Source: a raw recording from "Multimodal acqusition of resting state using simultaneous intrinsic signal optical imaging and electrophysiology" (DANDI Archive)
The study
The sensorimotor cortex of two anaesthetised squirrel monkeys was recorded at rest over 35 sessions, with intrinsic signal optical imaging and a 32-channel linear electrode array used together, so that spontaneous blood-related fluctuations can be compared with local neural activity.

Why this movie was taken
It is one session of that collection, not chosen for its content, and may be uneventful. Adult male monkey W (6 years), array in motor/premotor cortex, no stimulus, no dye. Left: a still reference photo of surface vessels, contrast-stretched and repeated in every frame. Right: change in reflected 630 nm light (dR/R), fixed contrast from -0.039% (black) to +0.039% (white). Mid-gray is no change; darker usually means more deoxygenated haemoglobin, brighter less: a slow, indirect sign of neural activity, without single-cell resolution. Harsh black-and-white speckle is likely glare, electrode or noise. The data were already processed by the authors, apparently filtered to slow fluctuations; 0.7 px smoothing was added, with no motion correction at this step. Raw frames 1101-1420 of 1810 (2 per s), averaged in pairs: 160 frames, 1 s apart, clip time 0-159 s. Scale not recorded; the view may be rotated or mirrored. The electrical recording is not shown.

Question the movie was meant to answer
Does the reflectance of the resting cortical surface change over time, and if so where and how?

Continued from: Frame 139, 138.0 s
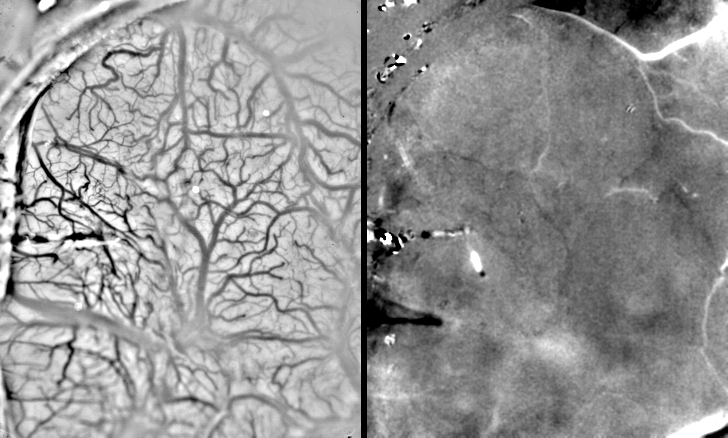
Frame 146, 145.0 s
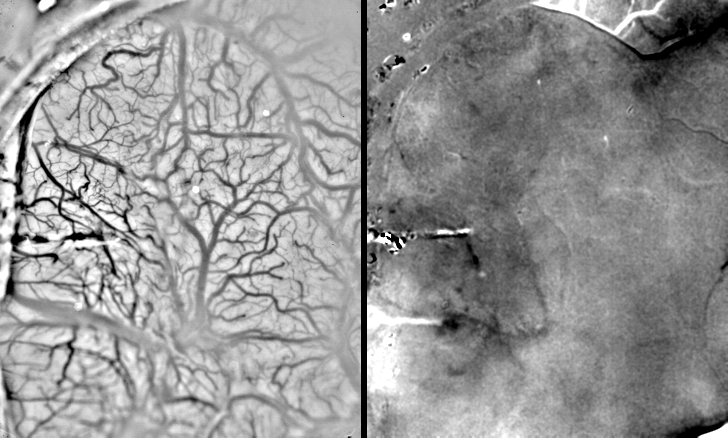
The cortex rebuilds a split oxygen balance in two steps. First, the oxygenated patch beyond the junction strengthens to 140-142 s while tissue on the far side of the trunk's base deoxygenates; both then fade by 145 s. From 142 s tissue on the array side deoxygenates, from the electrode shaft to a sharp edge short of the trunk, as far-side tissue lightens broadly. This resembles the soft territory of 119 s more than the narrow, strong column of 132-134 s: the column's own tissue darkens only about a third as much now. Two layouts sharing a border near the trunk support a vascular boundary, although neither their extent nor their spacing is regular.

A slender vessel along that edge darkens from 142 s and joins a dark line around the junction. If venous, it probably drains the darkened tissue; dilation is another possibility.

The peripheral vessel's margin darkens at 143 s and its branches lose their brightness by 144-145 s. The order is kept, but the delay is about 2 s against 7-10 s near 108-118 s. For 2-3 s the margin shows a dark edge beside a bright one, so slight displacement or uneven change across the vessel contributes, and the spread cannot be assigned wholly to travelling vasomotion.

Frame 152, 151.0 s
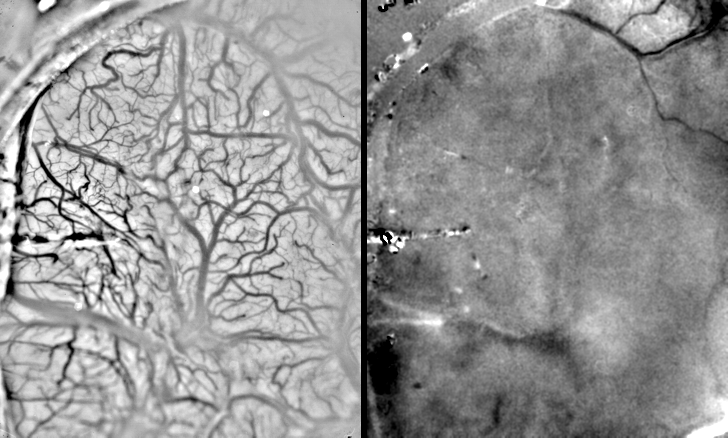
The cortex dissolves its split oxygen balance again and moves the deficit to the vascular junction. The array-side territory recovers mostly between 146 and 148 s, while the separate dark foci beyond the junction merge into a band that extends past the trunk's base, with a relatively oxygenated patch forming beside it. Supply probably catches up on the array side as it falls behind around the junction, through slow vasomotion, though blood drained from the recovering tissue could also darken the band if the vessels there are venous.

The peripheral vessel's darkness enters its branches at 145-146 s, is strongest at 147-149 s across the full width of margin and branches, and then weakens near the margin while the distal part stays dark. One continuous branching signal without paired edges favours a calibre or blood change over the displacement I allowed for at 145 s.

Tissue beyond the crossing vessel at the array-side margin swings from bright to very dark, crossing baseline near 148-149 s. The opposite window corner and the electrode-tip segment flip too, so movement may contribute, but the slender vessel beside the crossing vessel keeps its sign.

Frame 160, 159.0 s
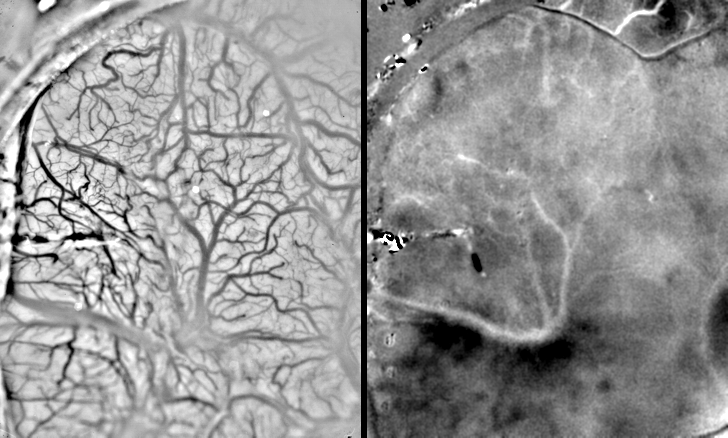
The central tree swings toward oxygenation as one connected network. The slender vessel beside the column lightens first, by 154 s, the trunk follows at 155-156 s, and by 158-159 s both converge on the junction and continue as one bright line along the crossing vessel to the array-side margin. This order suggests that the tree is venous and drains oxygen-richer blood into the crossing vessel; narrowing could also brighten it.

The junction band splits into two foci beyond the crossing vessel that deepen sharply after 156 s, so supply probably lags there. Tissue beside the trunk stays close to baseline, and cortex around the long straight vessel lightens broadly only by 158-159 s. The vessels thus brighten more than the tissue around them, unlike at 95 s, when both rose together.

The peripheral vessel's margin brightens from 152 s and its branches more faintly by 154-156 s; by 158-159 s both are fading, with a dark edge appearing along the margin. The electrode-tip segment turns dark by 154 s. Overall, resting reflectance changes repeatedly, locally and along vessels, without a fixed rhythm within the slow band this record keeps.

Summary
The resting motor/premotor cortex takes up oxygen continuously, while arterioles adjust supply and veins drain what is left. At 630 nm, the balance between them appears mainly as deoxyhaemoglobin. In this anaesthetised monkey the balance kept changing without a stimulus. Patchy tissue at 0 s reorganised within 15 s. By 37-42 s a column on the array side of the central trunk and a wedge beyond the vascular junction were relatively deoxygenated beside a trunk that brightened by 42 s. The central tree darkened to about 58 s, recovered by 65 s, brightened at 94-96 s, darkened at 103-109 s and brightened again at 155-159 s; its trunk and neighbouring tissue mostly changed together. The column was relatively oxygenated near 19 and 87 s and deoxygenated near 37, 114 and 132 s; at 145 s a weaker, broader array-side territory darkened instead. A peripheral branching vessel alternated between dark and bright, often from the margin into its branches. Slow vasomotion and shifting venous oxygenation probably explain much of this. Local neural activity, calibre, local movement and processing remain possible contributors.

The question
The movie answers the question partly. Reflectance clearly changed over time and place: compare 0 s with the split at 42 s, its near reversal in the column and beyond the junction at 86 s, the broader split at 119 s and the bright tree at 159 s. Changes took the form of soft tissue territories, branching vessels and single vessel segments. They usually reversed within about 5-20 s, but about 96% of the fluctuation power lies between 0.01 and 0.1 Hz, so the filter largely imposes that tempo and the return through zero. The field's average brightness also stays almost constant, as if any change common to the whole cortex had been removed. Removing a global signal can create negative correlations (PMC4923135), so opposite changes in two places are relative, and a body-wide pressure or breathing effect could not be seen. One wavelength cannot separate oxygenation from blood volume or calibre. A rigid shift of the picture explains no more than about 2% of its fine structure, although paired edges at some reversals leave small local movement possible. The fixed contrast saturates the strongest changes. Without the electrical recording, no link to neural activity can be judged: in anaesthetised mice, arterial oscillations at 0.06-0.2 Hz were found to be driven by neuronal activity (PMC12285523), so slow swings alone do not show a purely vascular origin.

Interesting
1. The layout of 42-46 s returned at 132-135 s: a dark column with a sharp border near the trunk, a dark focus beyond the junction and a bright far side (pattern correlation up to 0.78, above 99% of other well-separated moments). Vascular architecture may fix where supply and use diverge. Moderately sure of this recurrence, less of its cause. Test: cluster all sessions and compare the borders with flow maps and neural maps.

2. The peripheral vessel's margin often changed before its branches, by about 4 s over the whole record, but by anything from about 0 to 10 s at single reversals (6-7 s at 62-69 s, 7-10 s at 107-117 s, about 2 s at 143-145 s, nearly none at 131-137 s). This could be vasomotion travelling along an artery. Low confidence: a branching margin vessel in another session from the same monkey showed no reliable delay. Test: register the frames, then measure diameter and flow direction by faster imaging.

3. The tree and crossing vessel became one bright line at 155-159 s while foci beyond the junction darkened and tissue beside the trunk barely changed. This could be oxygen-richer venous drainage, or narrowing, beside a local supply deficit. The continuity is clear; the mechanism is uncertain. Test: multi-wavelength imaging with laser speckle, aligned with blood pressure and the array recording.

